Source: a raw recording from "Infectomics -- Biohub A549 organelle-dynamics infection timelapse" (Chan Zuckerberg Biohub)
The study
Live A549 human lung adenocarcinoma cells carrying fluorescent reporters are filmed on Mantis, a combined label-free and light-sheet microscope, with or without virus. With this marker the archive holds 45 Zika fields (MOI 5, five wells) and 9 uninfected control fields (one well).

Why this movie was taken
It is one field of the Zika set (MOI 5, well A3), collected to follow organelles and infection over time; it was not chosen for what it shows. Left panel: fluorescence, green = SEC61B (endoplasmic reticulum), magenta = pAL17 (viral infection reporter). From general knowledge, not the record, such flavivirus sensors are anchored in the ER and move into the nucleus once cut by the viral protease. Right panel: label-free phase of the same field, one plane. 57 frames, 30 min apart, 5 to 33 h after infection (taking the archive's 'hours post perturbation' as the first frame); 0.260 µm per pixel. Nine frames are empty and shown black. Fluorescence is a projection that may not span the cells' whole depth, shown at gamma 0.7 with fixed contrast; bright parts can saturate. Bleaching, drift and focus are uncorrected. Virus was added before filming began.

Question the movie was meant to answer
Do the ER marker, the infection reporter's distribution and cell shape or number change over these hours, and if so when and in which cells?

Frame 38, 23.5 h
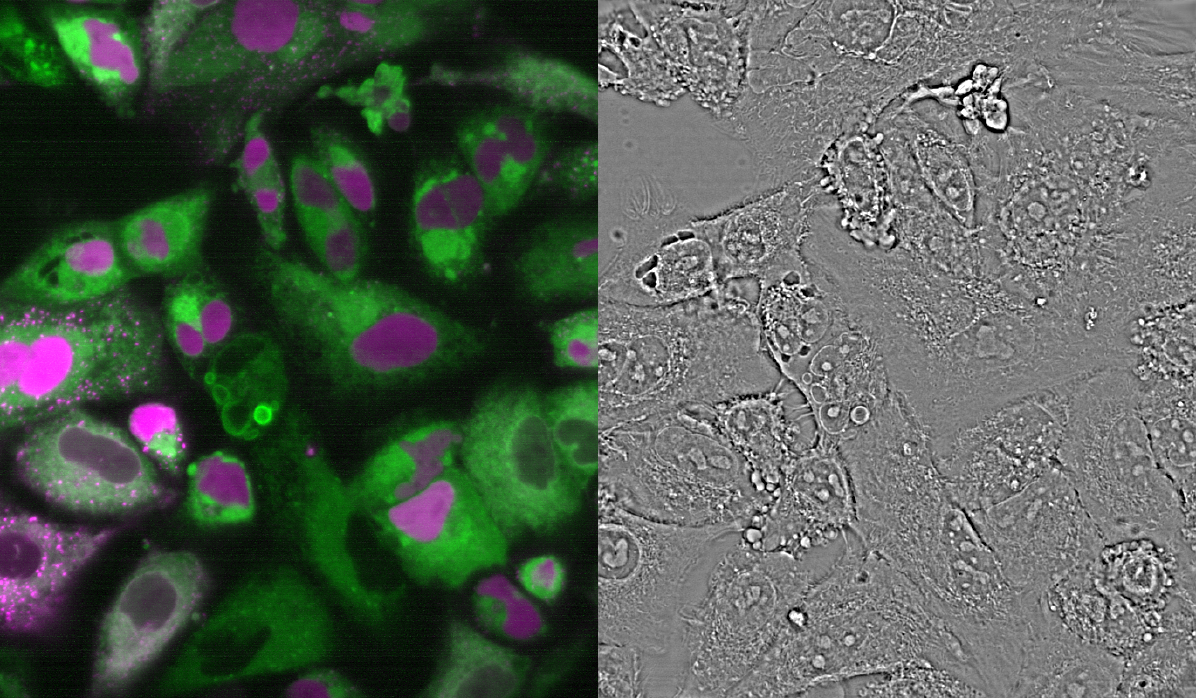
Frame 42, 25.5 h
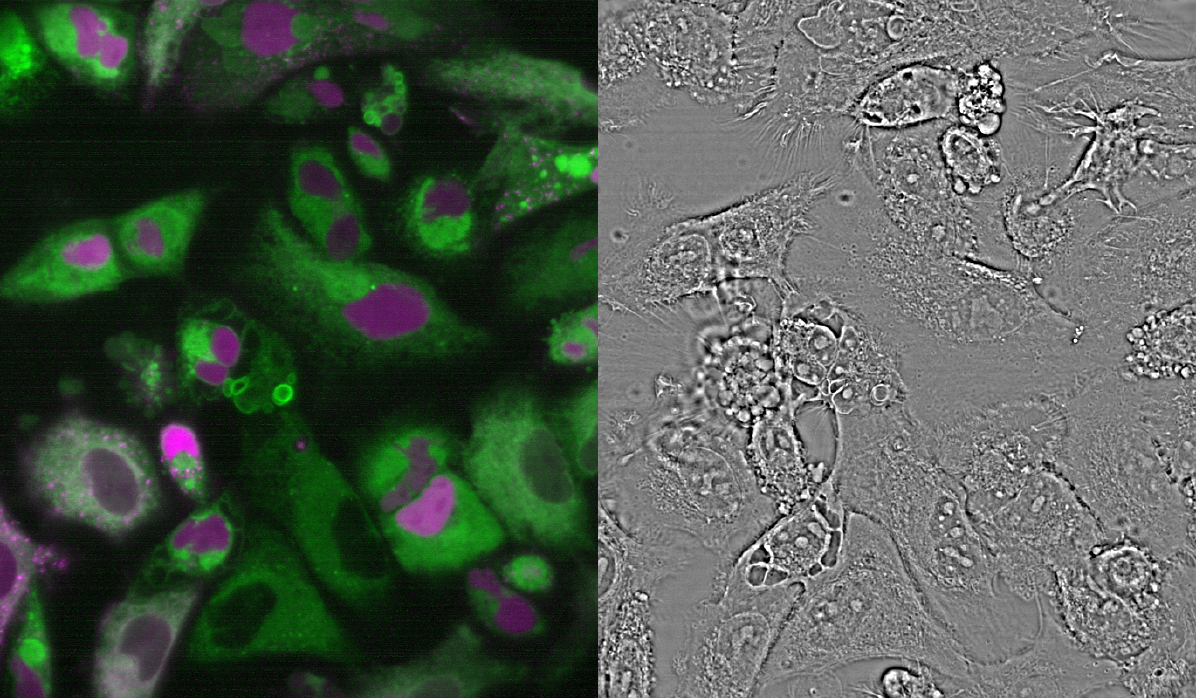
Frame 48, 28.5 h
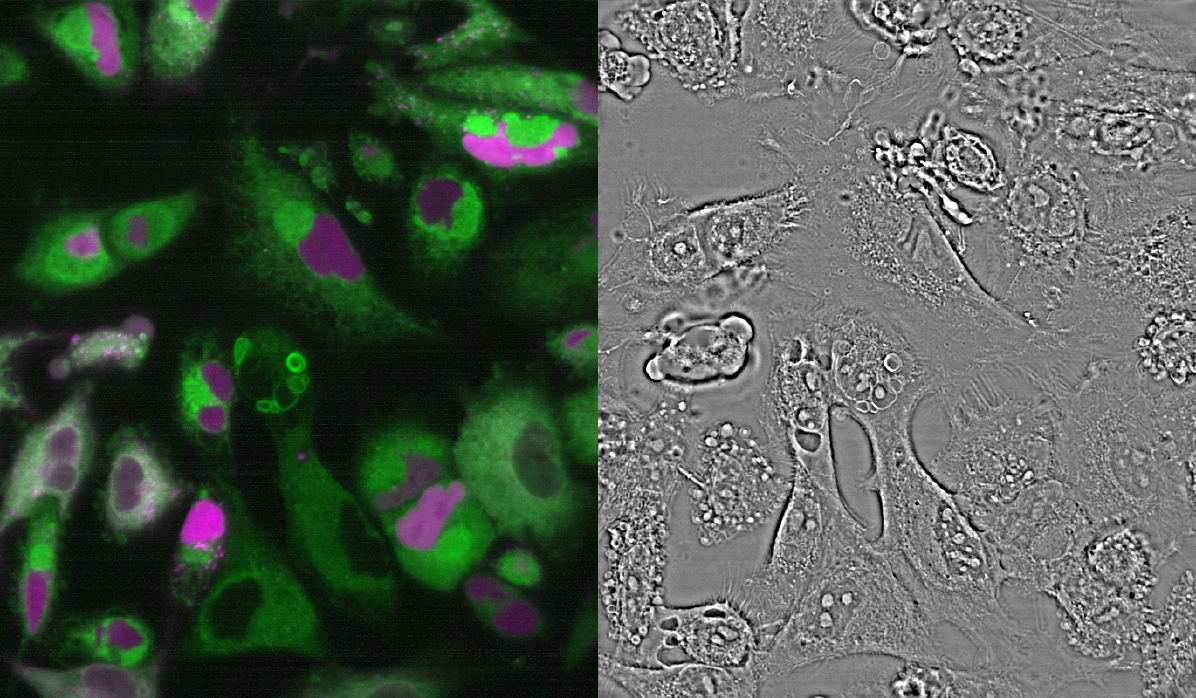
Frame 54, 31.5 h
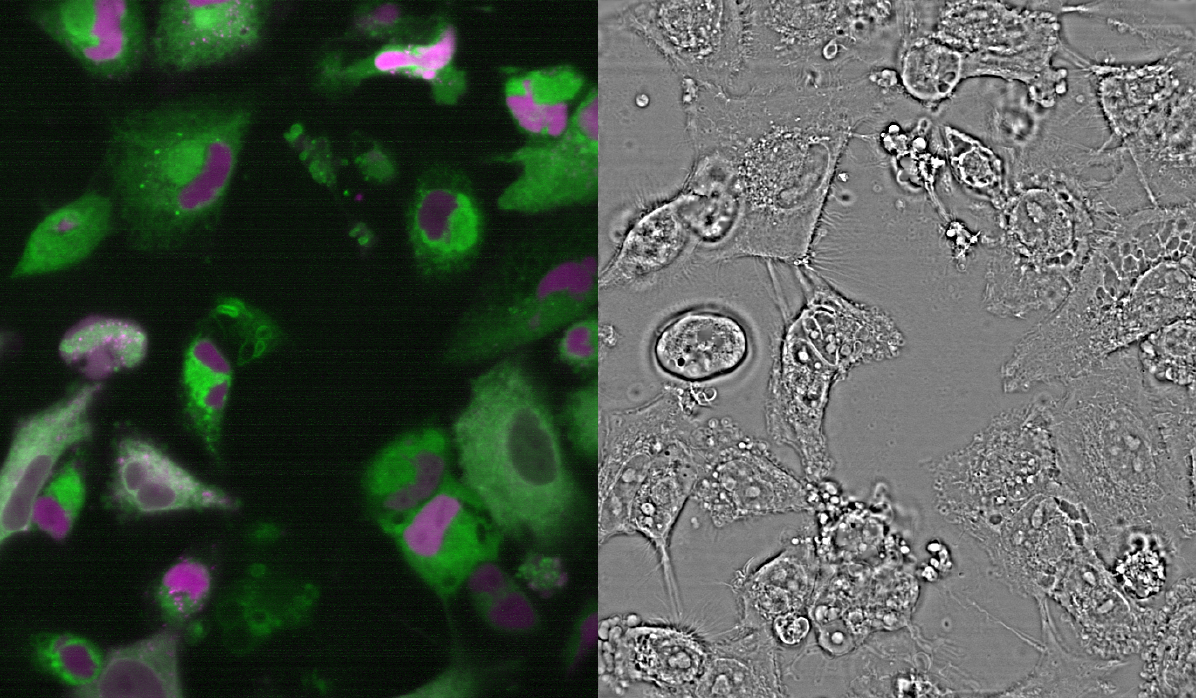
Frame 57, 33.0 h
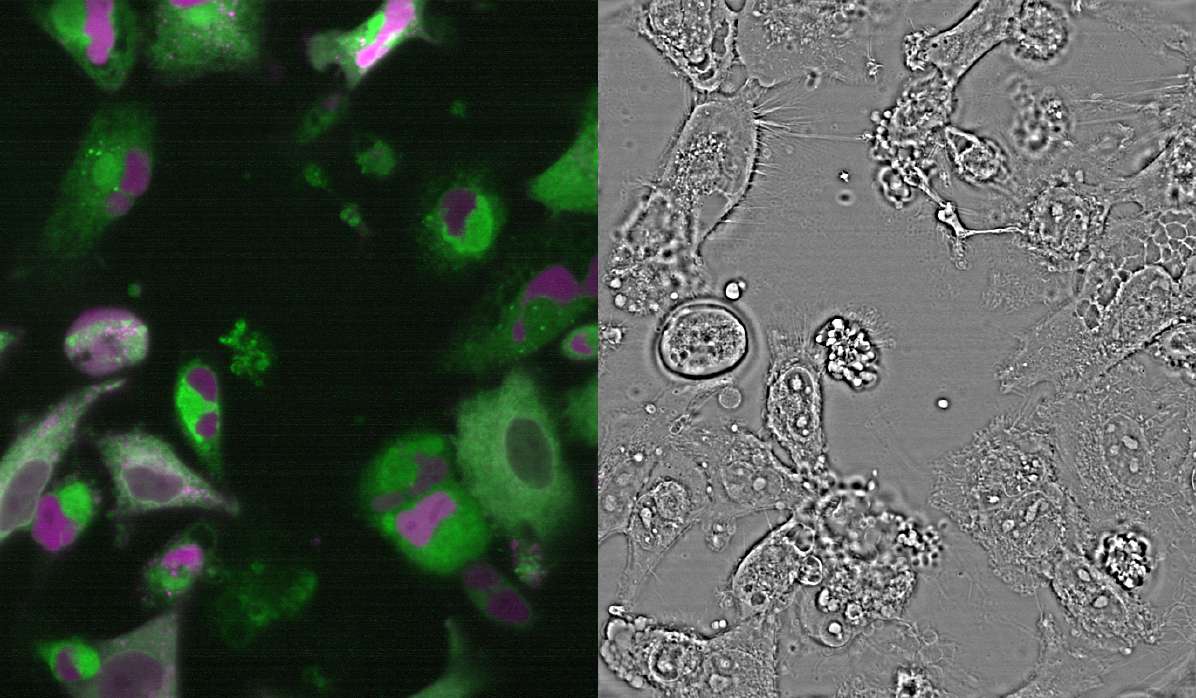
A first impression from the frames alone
A violently collapsed cell reorganises into a smooth, stable oval that keeps reporter and ER. The cell is spread at 25.0 h and by 25.5 h is a blebbing mass with most reporter signal gone. It does not scatter. Its fragments gather by 27 h, form a compact body with two large terminal blebs by 28 h, and by 30.5 h a smooth, phase-bright-edged oval that holds a SEC61B band with granules and a separate pAL17 region until 33 h. Other deaths in the field end as beaded debris. Partial leakage followed by resealing, secondary swelling of a corpse, or a still intact rounded cell are all possible (inference).

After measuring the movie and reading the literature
Dying cell's blebs give way to smooth oval
In a Zika-treated well, one large cell suddenly rounded into a mass of blebs and over about 4.5 hours became a smooth oval that kept part of its fluorescent contents; three cells in two other Zika fields did much the same, which looks like an ordinary late stage of cell death, although no test of membrane leakage or cell death was made.

No dye, caspase reporter or z-stack exists here, so whether the cell is dead, leaky or sealed is untested. What is seen is a change of shape and of projected signal.

A large binucleate cell with saturated nuclear reporter lies flat at 25.0 h. At 25.5 h it is a mass of blebs over part of its old footprint, with retraction fibres behind it. The blebs do not scatter; they become fewer and larger, and by 30.0 h the body is a smooth oval, which lasts to 33.0 h. Its position is continuous from the mass onwards and nearby bodies stay separate. The description therefore holds.

The signal needs care. Magenta falls from 5181 to 259 and returns to 1407; green falls from 3713 to 348 and returns to 1306. Lift out of the projected depth explains the return, but a mitotic neighbour loses only 35% when it rounds, so real loss is likely to be part of it. At 25.5 h magenta falls more than green, which leaves leakage open. Afterwards there is no sign of continuing loss, and diffuse reporter stays in the end blebs and cap.

Four cells in three of five Zika fields follow this order, in 1 to about 4.5 h. None re-spreads while it can be followed. They were found by looking for this form, so four of four is not a rate. The one uninfected field has too few deaths to test dependence on virus.

The best reading is a dying cell whose blebs merge or are taken back into a closed body before lysis (about 75%). I first favoured swelling towards secondary necrosis, but only this cell grew late; two others measured shrank. That narrower reading stands at about 45%. One B2 body lost reporter and phase contrast late, as lysis would give, but a cell crawling beneath confounds it. Resealing (about 12%) and survival (about 5%) are not excluded.

The record has no paper. The nearest paper reports gasdermin E cleavage and lytic death of Zika-infected A549 cells; others show blebbing then ballooning, or fragmentation without gasdermin E, and secondary necrosis without it. The mechanism here cannot be named. What is left as new is single-cell order and timing in four cells, a small addition. The phase shapes are single-plane and not a projection effect; the amount of reporter retained could be.

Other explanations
1. Leakage then resealing, about 12%. For: end signal only 27-35% of start, larger magenta than green fall at frame 42. Against: both colours, one membrane-bound, end at similar fractions, and signal returns, so height can explain part. Cannot be tested without a dye.
2. Optical component, compatible with any reading, about 70% that it contributes substantially: material above the projected depth at frames 42-44. For: defocused phase, both colours drop and partly return. A mitotic neighbour that rounds also dips and returns, but only by 35% (magenta 2363 to 1533 to 2325), against 95% here, so this control does not account for the whole drop.
3. Living rounded cell or recovery, about 5%. For: closed outline, retained contents. Against: no recognisable nucleus, no re-spreading in 3 h (short follow-up).
4. Another cell moved in, about 3%. Against: continuous centroid and intermediate forms.
5. Aberrant mitosis, about 2%. Against: the neighbouring mitosis rounds smoothly, shows a plate and divides. Remaining 3%: none of these.

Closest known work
Nearest: PMC9381041 (opened). Zika-infected A549, Huh-7 and JEG-3 cells show pyroptotic death with LDH release and gasdermin E cleavage; JEG-3 show swelling with balloon-like structures, suppressed by knockout. Its Fig. 2A caption describes phase-contrast images of A549 at 72 h. Same: virus and cell line, dying cells with altered outline. Differs: fixed time points, no single-cell order, no ER or protease reporter; and swelling is not consistent in my cells.
PMC5216131 (opened): cells bleb and then balloon when DFNA5/gasdermin E is present, or break into small bodies when absent; time-lapse for etoposide-treated macrophages. Same order; other cells and stimuli.
PMC8788236 (opened): H7N9-infected A549 swell and bubble; gasdermin E knockout cells shrink and fragment.
PMC12697764 (opened): secondary necrosis can occur without gasdermin E, so shape does not name the executor.
PMC9640912 (opened): similar ER-anchored reporter with nuclear release; passages read do not describe this sequence.
PMC5655817, PMC6170572 (anastasis reviews; not opened).
Left as new: only the single-cell order and timing in 4 cells with these two reporters.

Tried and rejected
Repeated or spliced frames: none at 38-57, phase change between frames is even. Display change: background steady. Different cell: rejected from the mass onwards. Unique to this cell: rejected. General late swelling: not supported, 1 of 3 bodies. Projection: cannot make the phase shapes, which are single-plane, but can make much of the signal dip and return, so absolute signal retention is unsafe. Saturation biases the starting magenta downward. Fields were chosen from those offered and frames were sampled; no death census was made.

